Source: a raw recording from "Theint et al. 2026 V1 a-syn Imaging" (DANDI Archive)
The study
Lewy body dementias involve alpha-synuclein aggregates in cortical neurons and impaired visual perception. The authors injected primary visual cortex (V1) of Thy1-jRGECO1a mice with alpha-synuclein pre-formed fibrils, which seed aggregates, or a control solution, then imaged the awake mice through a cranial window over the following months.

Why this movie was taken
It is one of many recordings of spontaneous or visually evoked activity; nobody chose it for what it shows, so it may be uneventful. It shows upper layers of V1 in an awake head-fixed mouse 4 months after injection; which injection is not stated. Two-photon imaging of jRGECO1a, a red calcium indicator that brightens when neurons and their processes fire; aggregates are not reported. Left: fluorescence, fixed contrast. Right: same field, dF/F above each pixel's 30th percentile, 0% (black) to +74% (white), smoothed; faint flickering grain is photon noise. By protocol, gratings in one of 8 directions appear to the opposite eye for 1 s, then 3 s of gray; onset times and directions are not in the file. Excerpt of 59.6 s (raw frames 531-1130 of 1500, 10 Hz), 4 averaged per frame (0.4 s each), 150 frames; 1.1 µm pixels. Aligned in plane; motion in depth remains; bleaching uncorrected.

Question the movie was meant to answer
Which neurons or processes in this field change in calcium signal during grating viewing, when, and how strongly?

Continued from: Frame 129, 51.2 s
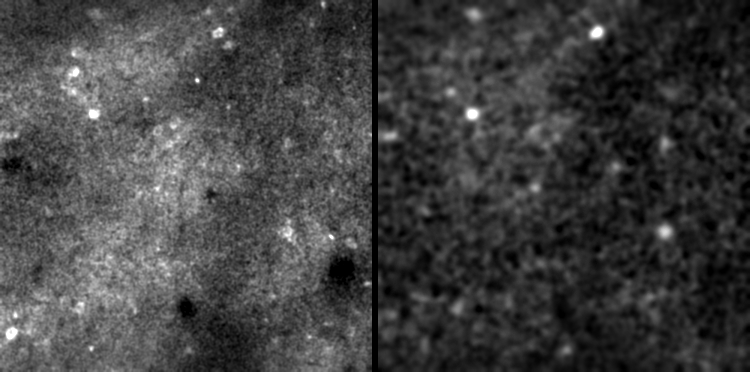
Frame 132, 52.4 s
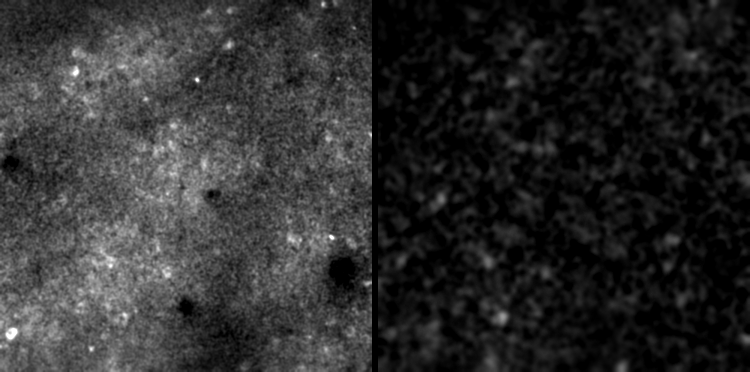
The shared activation winds down within about 1.2 s, and its neurons leave it at different rates while a few others join late. The upper-left neuron fades stepwise, still bright at 51.6 s, weaker at 52.0 s and nearly gone by 52.4 s. This fits a burst ending and calcium being cleared, and strengthens the case that its jump was real firing. The cell between the central and largest vessels also weakens gradually. The top-edge cell drops from over 100% dF/F to about 30% in 0.4 s and to baseline by 52.0 s; a single short burst would leave such a trace with an indicator this fast.

As the neuropil recedes, a cluster of sources above-left of the central vessel brightens at 51.6 s, then two lower-left cells at 52.0 s, one still faintly raised at 52.4 s. Late recruitment could reflect delayed input, a response to the end of the grating or spontaneous firing.

The neuropil declines smoothly and is still slightly above baseline at 52.4 s, without the deep collapse seen near 44, 48 or earlier beats. Drive is evidently withdrawn less abruptly after this activation.

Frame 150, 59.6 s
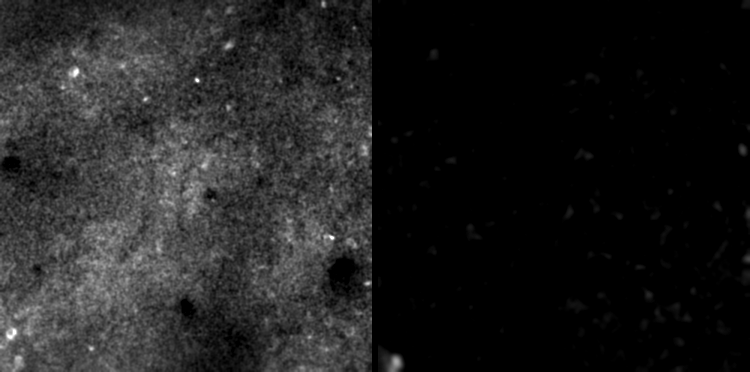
The shared activity becomes weaker and less regular, while single neurons keep firing strongly. The neuropil rises about 9% at 54.0-54.4 s, then withdraws from the right and is raised only on the left at 54.8-55.2 s. One neuron below the central vessel is near or at the top of the dF/F scale at these times; it is where the sustained neuron began firing at 22.8 s, 32 s earlier. A lower-left cell is moderately raised. Both have faded by 56.0 s, as the neuropil reaches a trough.

The neuropil rises again from 56.8 s and peaks at 57.6 s, mostly on the right and below, then declines through 58.8 s. The peaks at 54.0 and 57.6 s fall between the beats expected near 55 and 59 s, so the 4 s rhythm is less clear here; spontaneous or arousal-related input may mask it.

The lower-left-corner neuron jumps to about 90% at 58.8 s, again 16 s after its previous onset, and is still bright at 59.6 s as the neuropil sinks 6% below baseline. Its onset is on the expected beat, so it is probably grating-driven rather than independent, even though its neighbours hardly respond this time.

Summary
In upper V1, excitatory neurons fire sparsely within a neuropil of dendrites and axons. Spiking admits calcium, which brightens jRGECO1a; the signal then decays as calcium is cleared, with a half-time of 0.1-0.2 s in these transgenic lines [PMC6181368]. Over the minute, a few scattered neurons repeatedly reached strong dF/F while the neuropil rose and fell by about 10-15% across the field. Neuropil rises recurred every 4 s from the start (near 3, 7, 11, 15, 19, 23, 27, 31, 35, 39, 43, 47 and 51 s), lasting about 1 s and often followed by a dip below baseline. Others fell between beats (5.2-5.6, 13.2, 17.6, 25.6-26.0, 57.6 s), and the rhythm blurred after 52 s. The strongest single response, at 40.8 s, was also off the beat.

The leading cells changed from cycle to cycle, as different grating directions would produce, but several returned 16 or 32 s later. Some neurons outlasted the neuropil, as at 46.8-47.6 s. Small focal shifts are possible, notably near 19 and 26-28 s, but structures that never fire mostly kept their contrast through the rises and collapses, so most of these are probably changes in activity. Nothing here identifies the injection or shows aggregates.

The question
Largely, without the stimulus log. Scattered somata change most, several passing the +74% display limit; the neuropil changes less but more broadly. At 30.8 s, three upper-left neurons and one between the central and largest vessels are strong. Other clear cases are the cell below the central vessel (22.8-27.6 s), the cell between the central and largest vessels at 35.6 s, the cell right of the central vessel (40.8 s, roughly 150%) and the upper-left cell (51.2-52.4 s). The 4 s neuropil rhythm matches the protocol, and neuropil in mouse V1 is known to respond to gratings more reliably than nearby somata [PMC5519560]. Grating drive is therefore the likeliest cause, though movement or arousal evoked by the gratings could share the rhythm. Without onset times and directions, no cell's tuning can be measured.

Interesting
1. The pattern of active cells tends to repeat after 32 s, as expected if eight directions run in a fixed order at 4 s intervals. The upper-left neuron fired at 15.2 and 19.2 s and again at 47.6 and 51.2 s. The resemblance is weak but exceeds most shuffles of the cycles; two of three other grating recordings show it and two spontaneous ones do not. This favours direction-selective visual responses over movement, with moderate confidence. The stimulus log would settle it.

2. The lower-left-corner neuron began firing at 10.8, 26.8, 42.8 and 58.8 s, exactly 16 s apart, and the soma between the central and largest vessels at 30.8 and 46.8 s. If directions run in order, those 16 s apart are opposite and share an orientation, so both may be orientation-tuned. The timing is clear; the interpretation depends on the unknown order.

3. A rimmed lower-left soma stayed bright with little dF/F, and many compact spots never changed. In mouse V1, jRGECO1a accumulates in lysosomes as bright, poorly responsive puncta [PMC4846379], which could explain the spots; high expression or chronically raised calcium could explain the soma. Lifetime imaging and post-mortem staining for lysosomes and aggregates could separate these and test any link to pathology.

